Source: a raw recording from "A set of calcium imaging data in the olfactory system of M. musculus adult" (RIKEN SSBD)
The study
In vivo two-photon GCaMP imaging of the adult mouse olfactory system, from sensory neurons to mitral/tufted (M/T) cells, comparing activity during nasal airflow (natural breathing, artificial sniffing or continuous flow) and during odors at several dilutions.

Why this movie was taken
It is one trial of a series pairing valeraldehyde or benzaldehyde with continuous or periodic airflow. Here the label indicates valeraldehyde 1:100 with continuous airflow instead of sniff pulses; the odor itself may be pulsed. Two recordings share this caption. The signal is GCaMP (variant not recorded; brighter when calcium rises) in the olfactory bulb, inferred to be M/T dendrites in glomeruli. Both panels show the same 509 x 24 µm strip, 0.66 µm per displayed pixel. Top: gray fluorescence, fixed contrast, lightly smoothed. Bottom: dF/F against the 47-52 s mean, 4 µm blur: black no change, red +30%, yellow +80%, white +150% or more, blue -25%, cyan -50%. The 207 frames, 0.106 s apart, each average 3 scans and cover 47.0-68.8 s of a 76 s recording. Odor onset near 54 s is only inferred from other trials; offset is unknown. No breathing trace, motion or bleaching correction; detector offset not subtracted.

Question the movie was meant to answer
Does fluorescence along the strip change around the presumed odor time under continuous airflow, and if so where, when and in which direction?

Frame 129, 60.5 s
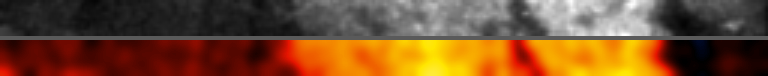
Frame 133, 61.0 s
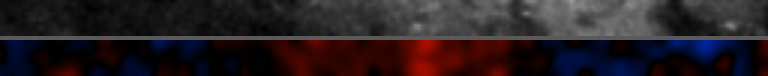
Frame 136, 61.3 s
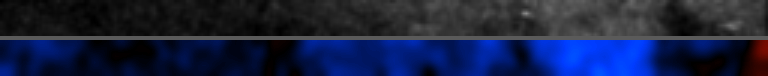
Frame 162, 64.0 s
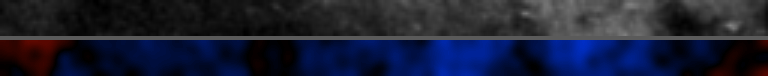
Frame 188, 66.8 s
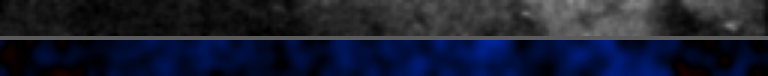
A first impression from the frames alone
Glomerulus-specific undershoot after the last burst, with unequal recovery times. Frames: when the next burst fails to appear, the tuft falls below its pre-odor level to about -25% by 61.3 s, stays low to about 62.3 s and recovers over about five seconds. The neighbour falls to about -10 to -15%. The first responder loses about 8-10% and recovers by about 63.2 s. Onset takes a few tenths of a second but recovery takes seconds. Inference: ongoing activity supported by tonic airflow-driven input is silenced by lingering interneuron inhibition or by reduced release from adapted sensory terminals. The tuft also fluctuates most before odor, which fits its having the most ongoing drive to lose.

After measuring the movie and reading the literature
Post-odor calcium dip recovers unevenly across glomeruli
When valeraldehyde bursts stop, calcium in all four responding parts of this strip falls below its pre-odor level in three of three trials, and the parts recover at repeatably different speeds, but much of the reported difference in depth comes from uncorrected background and the cause is untested.

What cannot be settled comes first: there is no sensory-terminal signal, no drug, no no-odor trial and no static label, so the mechanism is untested.

The dip is real as a fluorescence change. When valeraldehyde bursts end, all four responding domains fall below their pre-odor level in 3 of 3 trials (12 of 12 domain-trials), while the domain at the right end falls only 2-6%. Lateral shifts are small, and averaging three scans cannot create a drop lasting seconds.

Its depth was misread. The colour panel divides by brightness plus about 50 gray units of background, shrinking percentages where tissue is dim. Corrected, tuft and neighbour in the main movie are about -34 and -26%, not -25 and -10 to -15%. A tuft excess nevertheless remains in 3 of 3 trials and is twofold in the periodic-air trial (-55 against -27%). The depths of the two dim domains depend on an offset I can only estimate.

Unequal recovery is the best-supported part. By about 64 s the first domain has recovered fully, the tuft retains 52-61% of its dip and the neighbour 69-108%: the same order in 3 of 3 trials. The dim stretch cannot be ranked reliably against the neighbour, and slow time constants are not determined in this clip.

Airflow-locked activity offers a partial clue. In the one periodic valeraldehyde trial the tuft's oscillation falls about 90% in the first 1.2 s and returns over about 4 s; the neighbour's also collapses. But the first domain dips while keeping its oscillation in proportion to its brightness, and the right domain loses half its oscillation with hardly any dip. The tuft's relative oscillation also returns before its mean does. Lost airflow drive is therefore plausible for two domains, not a rule for the strip, and postsynaptic inhibition would look the same.

Benzaldehyde argues against a fixed glomerular property: 7 of 12 domain-trials dip, but the neighbour, excited just as strongly under continuous air, stays raised in 2 of 2, and the tuft there hardly changes. Still, 13 of 15 strongly excited domain-trials do dip, so inhibition or after-hyperpolarisation following activity is not excluded; lingering benzaldehyde may mask it.

I put about 50% on reduced excitatory drive and 35% on postsynaptic inhibition. Glutamate imaging of suppressed M/T glomeruli favours the first (PMC8059884); work on inhibited glomeruli favours the second (PMC3578271). Below-baseline M/T signals are known. What is left as new is a repeatable, domain-ordered recovery after odor, in one field, with the probable source paper unread.

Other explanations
1. Postsynaptic interneuron inhibition, within or between glomeruli: about 35%. For: fast onset, slow recovery, and 13 of 15 strongly excited domain-trials (mean excitation 0.48 or more) dip afterwards. Against: 2 of 15, the neighbour in 152 and 153, are excited 1.43 and 1.27 (against 1.21 and 1.15 in valeraldehyde) but stay +36 and +39%; the tuft beside it changes +3 and -4%. Strong activity is not always sufficient; lingering benzaldehyde could mask inhibition, so this does not exclude it.
2. Intrinsic after-hyperpolarisation, calcium extrusion or indicator undershoot: about 10%. For: the same 13 of 15. Against: the same 2 of 15; dips also occur in 4 of 7 domain-trials with mean excitation of 0.12 or less (159 first and dim, 154 dim, 153 dim), though several had a transient rise at onset and 153 dim was already suppressed during odor.
3. Motion, focus, bleaching or airflow change: about 5%. Lateral shift is at most 0.2 px in 156/157, 0.35 px in other movies; the extreme right edge brightens, which fits a small shift. Right-domain landmark correlation is 0.966; interior patterns of dipping domains fall to 0.85 (tuft, 156) and 0.75 (neighbour, 159), expected from real signal change but not proof against axial motion. Slow drift may contribute to dim and neighbour late levels.
Separately, background in the displayed dF/F very likely (over 90%) exaggerates the depth differences in 156; it cannot make the dip.

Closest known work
Nearest opened: PMC8059884 (passages). Same: odor-specific M/T glomerular calcium below baseline, with glutamate imaged too. Differs: suppression scored from onset to 0.5 s after offset. Left as new: the domain-ordered recovery over seconds after offset, and loss of the airflow-locked signal in one trial.
PMC4585128 (passages): peripheral habituation of M/T glomerular responses; 30 s odor, minutes.
PMC3578271 (passages): inhibited juxtaglomerular cells and glomeruli during odor; argued postsynaptic.
PMC11908152 (passages): suppressed M/T glomeruli and an inhibition model; during odor.
PMC7378796 (passages): sniff-locked sensory and M/T activity.
PMC4585128 and the others do not, in passages read, show this recovery order. PMC4672005 and PMC8275716 passages were read without a match. Patterson et al. 2013 (PMC3761593), on post-odor 'afterimages', could not be opened and may contain it.

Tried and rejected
Colour-panel percentages at face value: rejected for 156. My own earlier reading that depths are nearly even: withdrawn, since 159 shows a twofold tuft excess and the first and dim depths depend on the assumed offset. My time constants for neighbour and dim: withdrawn as absolute values (free-asymptote fits). My statement that oscillation loss tracks the dip generally: narrowed to tuft and neighbour; first and right contradict it. A rule that activity never suffices for a dip: rejected, 13 of 15 dip. The earlier +40 to +65% for the benzaldehyde neighbour is replaced by the offset-corrected +36 and +39%. My earlier description of landmark correlation as coming only from unresponsive domains was wrong: one of those regions was the neighbour.
Processing: each frame averages 3 scans (0.106 s), fast enough for a 0.6-s rhythm and sub-second recovery, and averaging cannot create a dip lasting seconds. Blur and light smoothing mix only near borders. The excerpt ends at 68.8 s, which limits slow recoveries. The dF/F rendering is what exaggerated the depth contrast. Detector offset is only estimated.

